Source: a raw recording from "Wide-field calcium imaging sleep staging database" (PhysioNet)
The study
A collection of GCaMP recordings from 12 mice at 16.81 Hz, in 10 s epochs scored by the authors as wake, NREM, REM or artefact. The database title indicates it was gathered for sleep staging from wide-field calcium imaging.

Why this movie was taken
It is one recording of many, not chosen for what it shows, and may be uneventful; this minute was picked to hold a change of scored state if there was one. It shows live wide-field GCaMP fluorescence, a calcium signal, over the whole dorsal cortex of mouse Ms8; single cells are not resolved. Author scores per 10 s: awake, NREM, NREM, awake, awake, awake. No stimulus or treatment is stated. Single panel, front of the brain apparently up, outside the brain black. Mid-grey is baseline, white +2.6%, black -2.6%, one contrast throughout. There are 504 frames over 0 to 60 s, each the mean of 2 and enlarged 4-fold. Scale not recorded. The whole-brain mean appears to have been removed, so shared slow waves are hidden and regions can look opposed.

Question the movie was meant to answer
How is calcium activity distributed over the dorsal cortex through this minute, and does its pattern differ between epochs scored as wake and NREM sleep?

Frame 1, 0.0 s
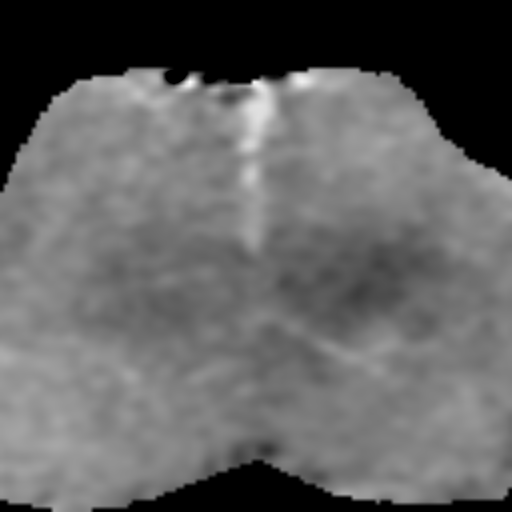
The system is the dorsal cortex of a living mouse, with motor areas toward the nose, somatosensory areas behind and lateral to them, retrosplenial cortex along the posterior midline and visual cortex at the back. Spiking and synaptic input raise calcium in the neurons, GCaMP brightens, and each point pools many cells and their processes. Callosal connections and shared thalamic and neuromodulatory input usually make matching areas of the two hemispheres rise and fall together. In other work, wakefulness brings varied regional activity linked to movement and sensation, whereas NREM brings slow waves as neurons alternate between active and silent periods. The recording asks whether such a difference appears here, although subtracting the whole-brain mean hides any wave shared by the entire cortex.

The mouse is scored awake, and its cortex is only mildly differentiated. Central-to-parietal cortex, probably including somatosensory areas, sits below the brain-wide average in both hemispheres, more deeply in the one that is probably the right, while frontal and posterior lateral cortex lie near or slightly above it. This may be relative quiet rather than inhibition. The bright anterior midline follows the sagittal sinus, so blood volume or brain movement probably contributes more there than neuronal calcium.

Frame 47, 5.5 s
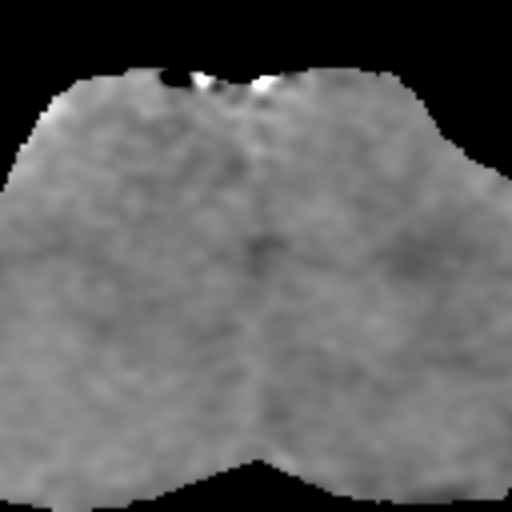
The awake cortex evens out in steps: the somatosensory-parietal areas that were below the brain-wide mean come close to it by 1.8 s, but probable right central cortex then sinks again to about 0.6% below from 2.1 to 2.6 s. It partly recovers near 3.7 s, when a small right parietal patch also rises slightly above its surroundings, is low again from 3.9 to 5.1 s, and reaches the mean only near 5.4 s. The left follows more weakly. By 5.5 s the clearest remnant is a small right lateral patch, possibly in somatosensory cortex. Second-scale dips shared across the hemispheres fit fluctuating thalamic and callosal drive, probably linked to small movements or shifts in arousal, but no behaviour is shown. Rising activity elsewhere could also lower these areas relative to the subtracted mean.

The sagittal sinus signal flips from bright to dark and back within about 2 s, and a thin oblique, vessel-like line in parietal cortex also fades and returns. This strengthens the view that blood or brain movement contributes there.

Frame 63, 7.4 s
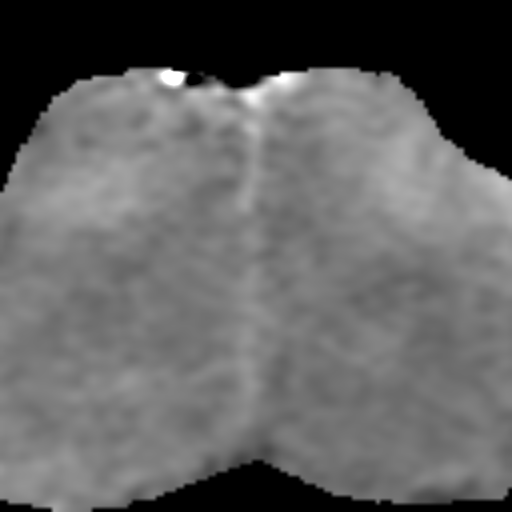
The awake cortex develops a weak front-to-back difference, roughly matched across the hemispheres. Anterolateral cortex, probably orofacial or forelimb motor and neighbouring somatosensory areas, rises slightly above the brain-wide mean: the probable right side is raised by about 0.4% from 6.3 s and strengthens to about 0.6% by 7.4 s, while the left holds a weaker rise that firms up at 7.3 to 7.4 s. Central-to-parietal cortex sinks slightly below the mean from 6.4 to 7.0 s, after the small right lateral dip has dissolved. Neurons there need not be falling silent, since an anterolateral rise lowers everything else once the mean is removed. Shared callosal and thalamic drive around a small face or limb movement could produce this pairing, but no movement is recorded.

The left anterolateral rim brightens intensely from 5.5 to 6.1 s and then fades before the paired rise strengthens, so a shift at the brain's edge may feed the early left signal but hardly the later one. The sagittal sinus brightens along its length at 6.8 s, together with the oblique parietal vessel line, then partly fades at 7.0 s, again more like blood volume or brain movement than neuronal calcium.

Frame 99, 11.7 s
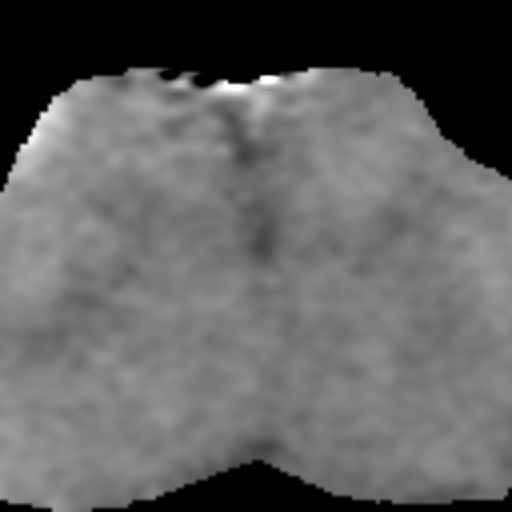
The cortex crosses the scored wake-to-NREM boundary at 10 s without an abrupt change of pattern. Anterolateral cortex stays above the brain-wide mean in both hemispheres, by about 0.5% on each side at 9.3 s, while central, probably somatosensory, cortex lies below it. The contrast weakens near 9.6 s and returns from 10.0 s as oblique raised bands, stronger on the probable right.

Right frontal motor cortex then pulses twice, forming a compact raised patch of nearly 0.8% at 10.9 to 11.0 s, dropping to under 0.3% and returning to 0.8% at 11.3 s, with little match in left frontal cortex. It has dissolved by 11.6 s, leaving a flatter map. Two brief local bursts of firing could do this; in other work NREM slow waves can be local and often begin frontally, but one pair of pulses cannot separate that from wake-like motor activity, and a shared wave would be subtracted.

The anterior midline turns dark by 8.1 s, is deepest near 9.0 s, fades and darkens again at 11.7 s, probably through sinus blood volume or brain movement. The bright left anterolateral rim from 11.6 s may likewise be an edge effect of movement.

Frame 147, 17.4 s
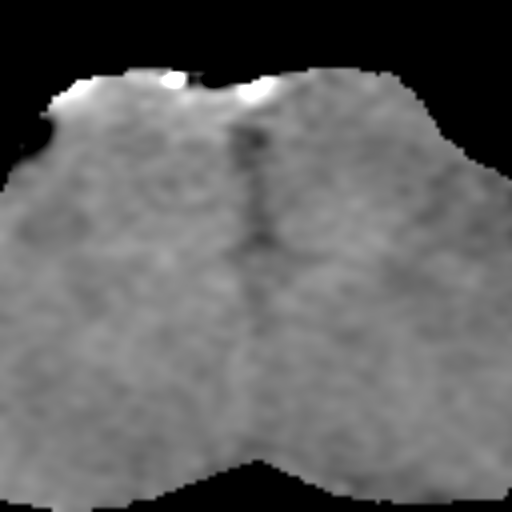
The cortex, now scored NREM, shifts its relative activity toward the back, partly in brief paired pulses. Right central, probably somatosensory, cortex first dips to about 0.6% below the mean at 12.1 to 12.5 s. Posterior cortex, probably including visual areas, then brightens sharply in both hemispheres at 13.7 to 13.8 s, by about 0.8% on the right and 0.6% on the left, subsides within about 0.3 s and repeats near 14.3 s, while central cortex sinks. Synchronous firing in matching posterior neurons could raise calcium this way, and two bursts about half a second apart would suit NREM slow-wave timing, but one pair makes no rhythm and mean subtraction may deepen the central lows, which are no stronger than the awake dips.

At 14.9 s the pattern jumps within one frame: the left posterior-lateral rise broadens, the low zone moves to frontal-to-central cortex, the sinus and its posterior junction darken and the left anterolateral rim brightens. Brain movement probably contributes. A right frontal-to-central low follows near 16.0 s and shrinks to a right parietal dip by 16.5 s that is faint by 17.2 s. At 17.4 s the rim flips from bright to intensely dark within one frame, again like movement, while weak lateral lows lie in both hemispheres, possibly in face or whisker cortex.

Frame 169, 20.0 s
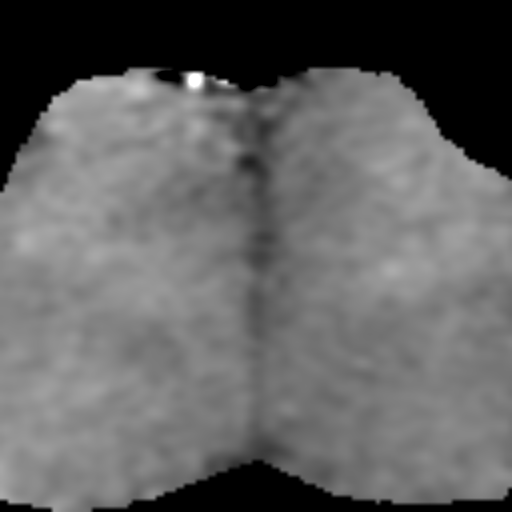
The NREM-scored cortex passes through what is probably a brain movement, then settles into a weak medial-to-lateral gradient. Between 17.4 and 18.5 s the left anterolateral rim flips from dark to intensely bright twice, and at 17.5 s a pair of thin mirrored crescents lights up behind frontal cortex for about one frame. Their sharp, symmetrical course suits the coronal suture or vessels beneath it, and a twitch or brief arousal could shift them, though no behaviour is shown. The right lateral low lasts through this episode and lifts only near 18.6 s, so movement may have shaped it.

Right medial frontal cortex, probably secondary motor, stays 0.2 to 0.3% below the brain-wide mean until about 20.0 s, with a weaker left counterpart from 18.6 s, while lateral, probably somatosensory, cortex lies slightly above. Posterior cortex rises briefly on both sides at 19.8 to 19.9 s. Medial neurons may be firing less under shared drive, or lateral activity may have risen. The contrast is no greater than in wake, so it does not identify NREM.

Blood is a strong alternative: the sinus darkening, mostly anterior at 17.4 s, extends along nearly the whole midline by 20.0 s, and greater blood volume there and in bordering tissue would absorb more light.

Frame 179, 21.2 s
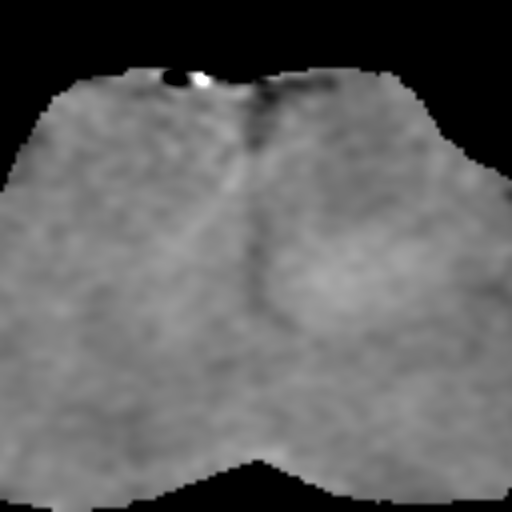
The NREM-scored cortex loses its medial-to-lateral gradient, then develops a central rise that is strongest on one side. The lows flanking the frontal midline have largely gone by 20.4 s, although the sinus stays dark until 21.1 s. This separation in time makes sinus darkening a less complete explanation for them; their neurons or local blood could have changed independently.

From about 21.0 s, right central-to-parietal cortex, probably limb somatosensory, climbs to about 0.5% above the brain-wide mean by 21.2 s, with a weaker left counterpart, while right frontal cortex begins to sink. A burst of local firing, loosely shared across the callosum, could raise calcium over these few frames.

In the last 0.1 s, the sinus darkening largely fades behind its anterior end, its posterior end flips from dark to bright, and oblique, vessel-like lines appear beside it. So abrupt a change favours brain movement over a slow blood-volume response. The central rise began slightly earlier, so movement is unlikely to be its only cause.

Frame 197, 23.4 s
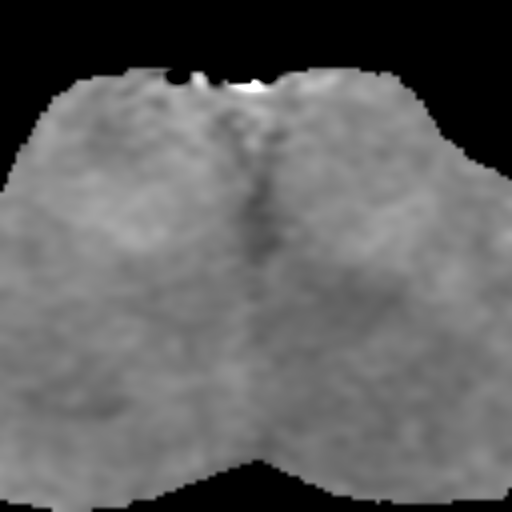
The NREM-scored cortex forms a front-to-back contrast in both hemispheres, then partly reverses it within about 2 s. The right central-to-parietal rise peaks near 21.3 s at about 0.6%, the left becomes as strong by about 21.8 s, and frontal, probably motor, cortex dips on both sides, deepest at 21.4 to 21.5 s. The rises persist to about 22.2 s and fade by 22.7 s. At 23.4 s, frontal-to-central bands lie above the brain-wide mean and parietal cortex below it, more deeply on the right.

The pairing and persistence make local neuronal firing more likely than movement alone. Frontal and parietal populations, probably linked across the callosum, may be active at different times. In anaesthetised GCaMP mice, delta-band waves travel from frontal to visuoparietal cortex and leave the two anticorrelated once the global signal is removed (PMC5648115). However, mean subtraction can manufacture opposition, and one reversal establishes neither rhythm nor travel.

The sinus darkens along its length at 21.9 s, then mainly anteriorly to centrally. That different course argues against sinus blood driving the cortical reversal, but local blood changes remain possible.

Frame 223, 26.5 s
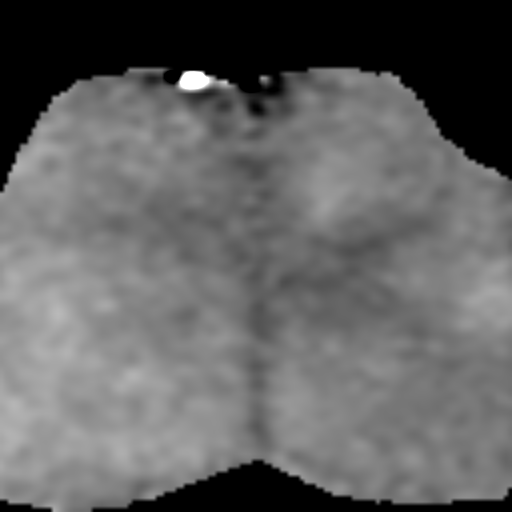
The NREM-scored cortex loses its shared front-to-back contrast, and its two hemispheres then diverge. The parietal lows have mostly faded by 24.5 s, leaving the map nearly flat at 24.9 s. From 25.1 s right frontal, probably motor, cortex holds a compact rise, which peaks near 25.6 s at about 0.6% with a weaker left match, joined by a right lateral, probably somatosensory, rise. From 25.9 s left parietal and then posterior-lateral cortex rises, to about 0.5% by 26.4 s, and left frontal-to-central cortex dips at 26.4 to 26.5 s, roughly reversing its 23.4 s arrangement. The right keeps a low band behind its shrinking frontal patch.

Local groups of neurons may be firing or falling silent with loose callosal coupling; in other work, NREM slow waves can be local. The right frontal patch lasts about a second, and the left posterior rise builds over half a second, so a single movement jolt is unlikely to explain either.

The sinus darkens along its whole length by 24.9 s, while adjacent cortex stays flat, so blood in the sinus does not simply set the cortical pattern. Local blood volume could still deepen the medial lows at 26.5 s.

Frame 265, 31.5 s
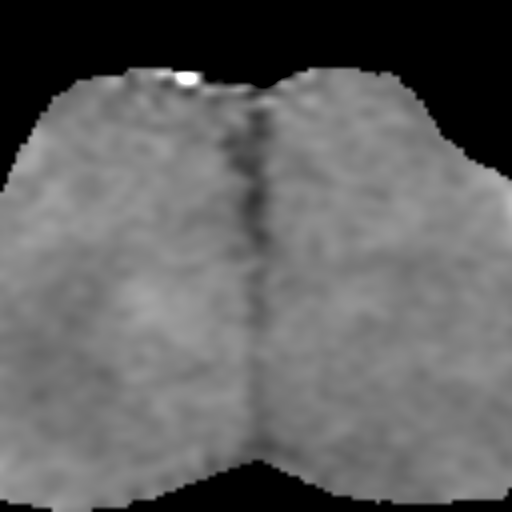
The cortex changes quickly just after the scored NREM-to-wake boundary at 30 s. Beforehand the hemispheric divergence subsides: the right frontal rise and the low band behind it weaken by 27.3 s and have largely gone by 28.2 s. Anterolateral cortex, probably face or forelimb sensorimotor, is slightly raised on both sides at 29.0 s and reaches about 0.5% at 29.5 s, beside a brief right posterior rise. A similar anterolateral rise occurred in scored wake near 7.4 s.

From 30.1 to 30.5 s both frontal, probably motor, areas fall to 0.4 to 0.5% below the brain-wide mean, anterolateral cortex sinks with them, and parietal cortex rises, most on the left. Arousal or a small movement could drive this paired change, but none is recorded and the 10 s scores do not time the awakening that closely. A similar pattern occurred in NREM near 21.6 s, so it is not a signature of waking, and mean subtraction may deepen the frontal low. Frontal cortex recovers by about 31.0 s. Left medial parietal cortex stays slightly raised to 31.5 s beside a lateral low, possibly in whisker cortex, with little match on the right.

The anterior sinus varies throughout, probably through blood volume or brain movement.

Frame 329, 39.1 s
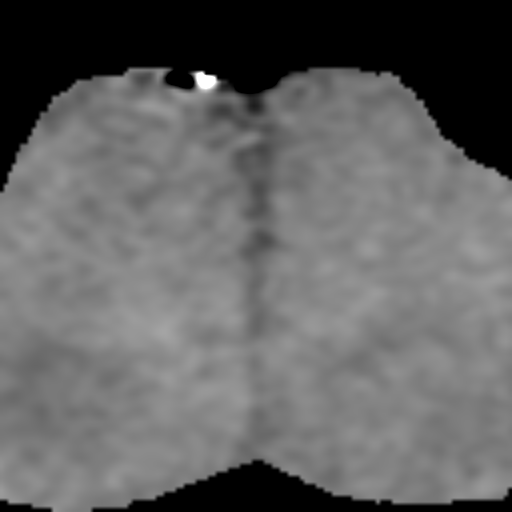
The cortex, scored awake, moves through a paired frontal rise and then repeated central ones before settling to a nearly even map. From 32.1 to 32.9 s frontal, probably motor, cortex lies above the brain-wide mean in both hemispheres, first more broadly on the left, then with a compact right patch that has a nearly equal left partner. By 33.8 s it has dropped below the mean, while central cortex, probably limb somatosensory, is raised in both hemispheres from about 33.1 to 34.6 s. Frontal firing followed by sensory firing could accompany a small movement, but none is recorded. By 35.3 s both rises have largely faded. The paired central areas rise again for about half a second near 37.2 s.

The paired central rises resemble that near 21.6 s in scored NREM, and at 38.6 s right frontal and lateral cortex brighten for about 0.2 s, much as near 25.6 s. Their recurrence in wake weakens a slow-wave reading and suggests circuits shared between states.

At 37.8 s weak lows flank the midline, as at 20.0 s, deeper on the right, from reduced firing or local blood. By 39.1 s the map is nearly even, with a faint left posterolateral low.

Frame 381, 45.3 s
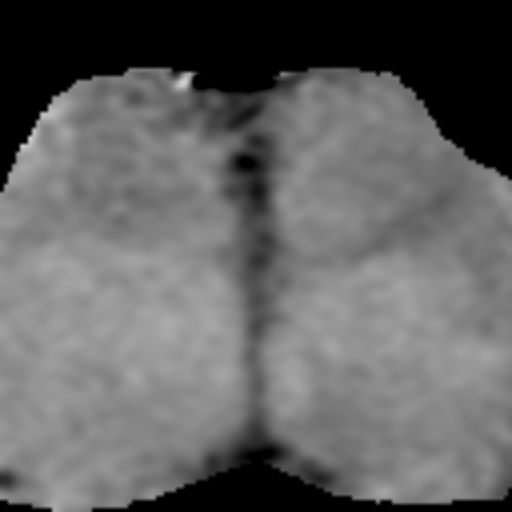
The awake cortex repeatedly takes on a low-frontal, higher-posterior pattern shared by both hemispheres. From 39.2 s compact central-to-parietal patches, probably limb somatosensory, rise together, reaching about 0.4% on the right and 0.6% on the left by 39.4 s, and frontal, probably motor, cortex dips from 39.5 s, more strongly on the right. Paired timing suits shared thalamic and callosal drive, perhaps around a movement: the left anterolateral rim flashes at 39.5 to 39.7 s, just after the patches have formed. The rises wane after about 40 s, and the right frontal low persists past 41.2 s. The map is nearly even by 44.3 s, apart from a brief right central-lateral rise at 43.3 s.

At 45.1 to 45.3 s central-to-parietal cortex rises broadly again on both sides, within about 0.2 s, and frontal cortex dips. A similar arrangement occurred near 21.6 s in NREM, so it does not separate the states. The sinus darkens along its whole length and at its posterior junction in the same frames, and the rim turns from dark to bright, so movement probably contributes. The sinus holds no neurons, so a calcium rise across the whole cortex, once subtracted, could also push it down; such an arousal-linked rise is possible, not shown.

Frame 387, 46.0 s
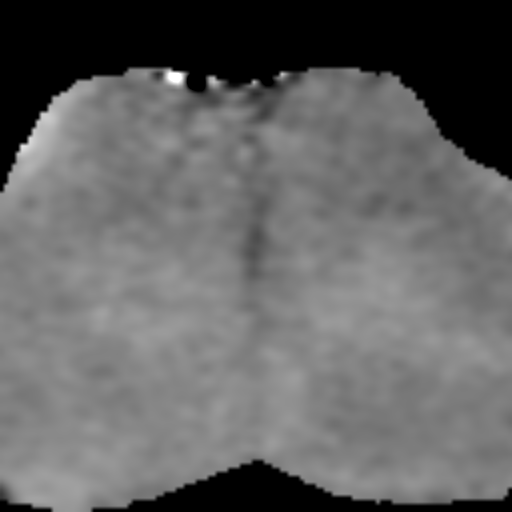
The awake cortex keeps its low-frontal, higher-posterior pattern for roughly half a second, then lets it fade. Central-to-parietal cortex, probably including limb somatosensory areas, stays above the brain-wide mean on both sides through 45.8 s. By 46.0 s a weaker rise remains, about half its peak on the left, and frontal, probably motor, cortex is still slightly low, more so on the right. This fits paired neuronal populations easing off as GCaMP releases calcium, although the contrast also weakens at 45.7 s and partly recovers at 45.8 s, so some of it may not be calcium.

The sinus behaves differently: it and its posterior junction pale by 45.7 s, darken again at 45.8 s and largely clear posteriorly by 45.9 s, while vessel-like side branches come and go. A cortex-wide calcium signal would hardly reverse twice in about 0.2 s, since even fast Thy1-GCaMP6f neurons take about 0.14 s to lose half their signal (PMC4177405), and the variant used here is not stated. The shared flicker of sinus, junction and side branches instead favours brain movement, which may also explain the cortical dip at 45.7 s.

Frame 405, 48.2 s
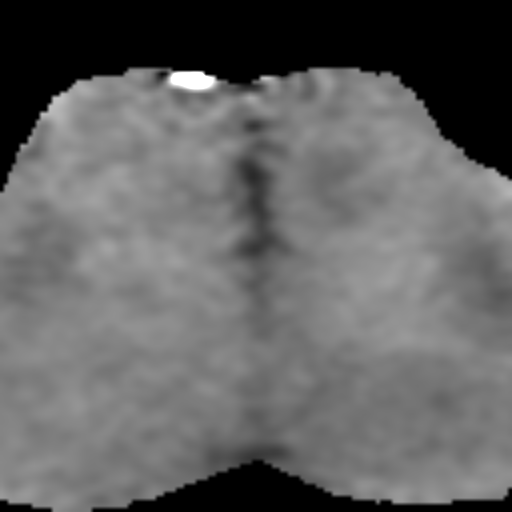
The awake cortex gives up its low-frontal, higher-posterior pattern and forms paired lateral lows beside mildly raised central cortex. From 46.8 to 47.1 s, the relative rise lies farther forward and lateral, probably in forelimb or neighbouring sensorimotor cortex, first clearer on the left and then on both sides, while right posterior cortex sinks slightly. Lateral cortex, possibly face or whisker somatosensory, is low in both hemispheres by 47.5 s and stays low, steady on the left at about 0.25% and deepening gradually on the right to about 0.3% by 48.2 s. Right frontal, probably motor, cortex never fully recovers, and its broad low narrows to a compact medial patch.

Shared thalamic and callosal drive to matching neurons probably pairs these changes, perhaps around a small movement, though mean subtraction could exaggerate the lows. Similar lateral lows occurred near 17.4 s in NREM, so they do not mark wake.

The sinus darkens, nearly clears at 47.5 s and darkens again. Because the lateral lows are present while it is clear, sinus blood does not simply produce them; local blood remains possible.

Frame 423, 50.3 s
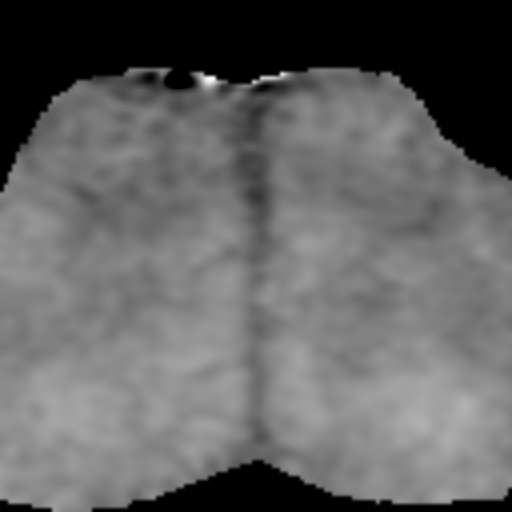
The awake cortex swaps a mild frontal bias for a posterior one within about 0.2 s, in both hemispheres. The lateral lows persist to 48.5 s, weaken at 48.9 s and are mostly gone by 49.3 s. Anterolateral and frontal cortex, probably sensorimotor, then sits slightly above the brain-wide mean on both sides from 49.3 s, and a compact right frontal patch peaks at 50.1 s. By 50.3 s posterior parietal cortex, probably with visual areas, is raised by about 0.5% on the right and clearly on the left, while a frontal-to-central band has sunk below the mean.

A synchronous burst in posterior neurons, paired by callosal or thalamic input, could raise GCaMP this fast. The frontal drop is quick for calcium unbinding, so mean subtraction probably deepens it. Fine vessel-like lines appear in the same step, so brain movement may contribute. The sinus stays dark along its length before and after, so its darkening does not track the switch. Posterior rises also occurred in NREM at 13.7 to 15.5 s.

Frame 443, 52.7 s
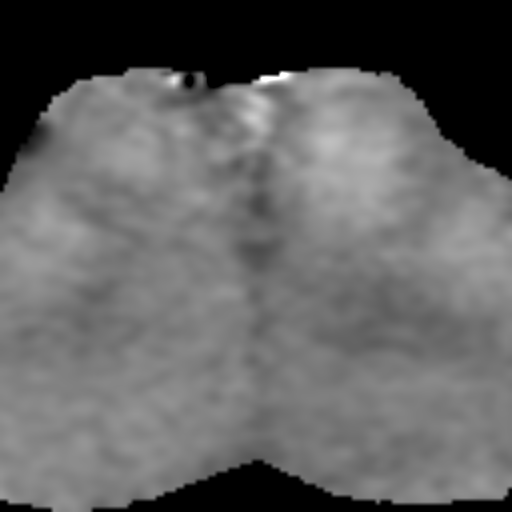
The awake cortex raises its right frontal, probably motor, activity twice, with paired lows between the rises. The right frontal rise rebuilds from about 50.5 s, peaks at about 0.7% near 51.2 s with a weaker left match, and has largely faded by 51.5 s. Crescent-shaped lows behind and lateral to frontal cortex are sharpest on both sides near 51.2 s and broaden through 51.9 s before weakening by 52.4 s. At 52.6 to 52.7 s right frontal cortex is raised again in much the same place, with paired lateral, probably sensorimotor, rises and a right parietal low. The posterior rise lingers, mostly on the left, to about 52 s.

Repeated firing in one motor population, perhaps around a movement, could explain the frontal rises. The mirrored crescents probably owe much to the coronal suture or vessels beneath it, because they follow the same sharp course as the bright crescents that flashed during the movement-like episode at 17.5 s; neighbouring areas falling relatively quiet may add to them. The anterior sinus brightens abruptly at 51.4 s as the frontal rise collapses within about 0.2 s, so blood or movement probably contributes there too.

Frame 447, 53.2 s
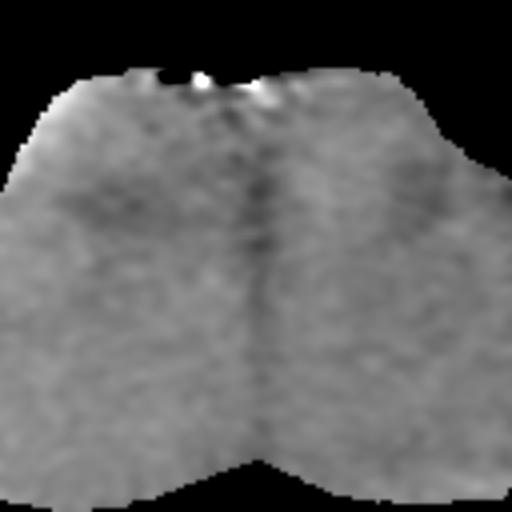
The awake cortex lets its second right frontal rise subside while paired lows form in anterolateral cortex, probably forelimb or face motor areas. The right frontal patch shrinks step by step from 52.7 s and is only a faint medial remnant by 53.2 s, a pace that fits firing having eased while GCaMP releases calcium. A left low appears faintly at 52.8 s, then deepens and widens toward the midline; a smaller right counterpart follows from about 53.0 s at the lateral border of the fading patch. Matching populations may be going relatively quiet together through callosal or thalamic input, perhaps after a movement, though local blood volume could also lower them.

The right parietal low largely vanishes and the right lateral rise halves by 52.8 s, as the left anterolateral rim flips from dark to bright, so movement may have contributed to them. Left lateral cortex changes little and stays slightly above the brain-wide mean. The new lows grow over several frames while the sinus stays dark, making a single jolt less likely.

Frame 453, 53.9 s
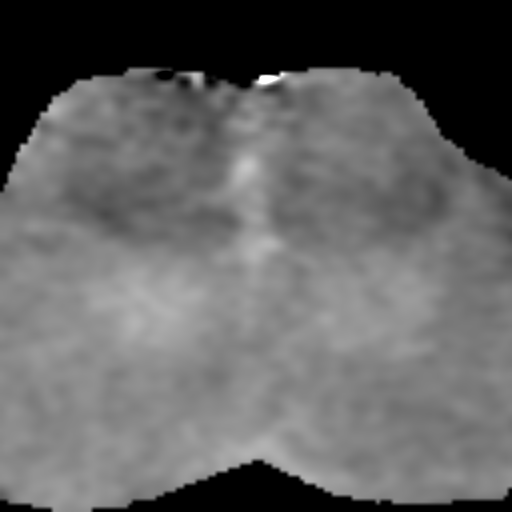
The awake cortex turns its paired anterolateral lows into the low-frontal, higher-central pattern seen near 21.6 and 45.3 s. Central cortex, probably limb somatosensory, starts to rise above the brain-wide mean by 53.4 s, first more clearly on the right, and by 53.8 s the left is at least as strong. The lows spread toward the midline until most frontal, probably motor, cortex is low by 53.9 s, so they were the start of a broader frontal low, not confined to face or forelimb areas as I suggested.

Growing central firing through shared thalamic and callosal drive could raise GCaMP over about half a second, and mean subtraction would then deepen the frontal low. Its sharp rear border may follow a motor-sensory boundary, though a suture or vessel could also shape it.

The sinus flips from dark to bright between 53.7 and 53.8 s while the cortical pattern simply continues. Blood or movement probably causes that flip; at 45.3 s the same pattern accompanied a dark sinus, so neither dictates the other.

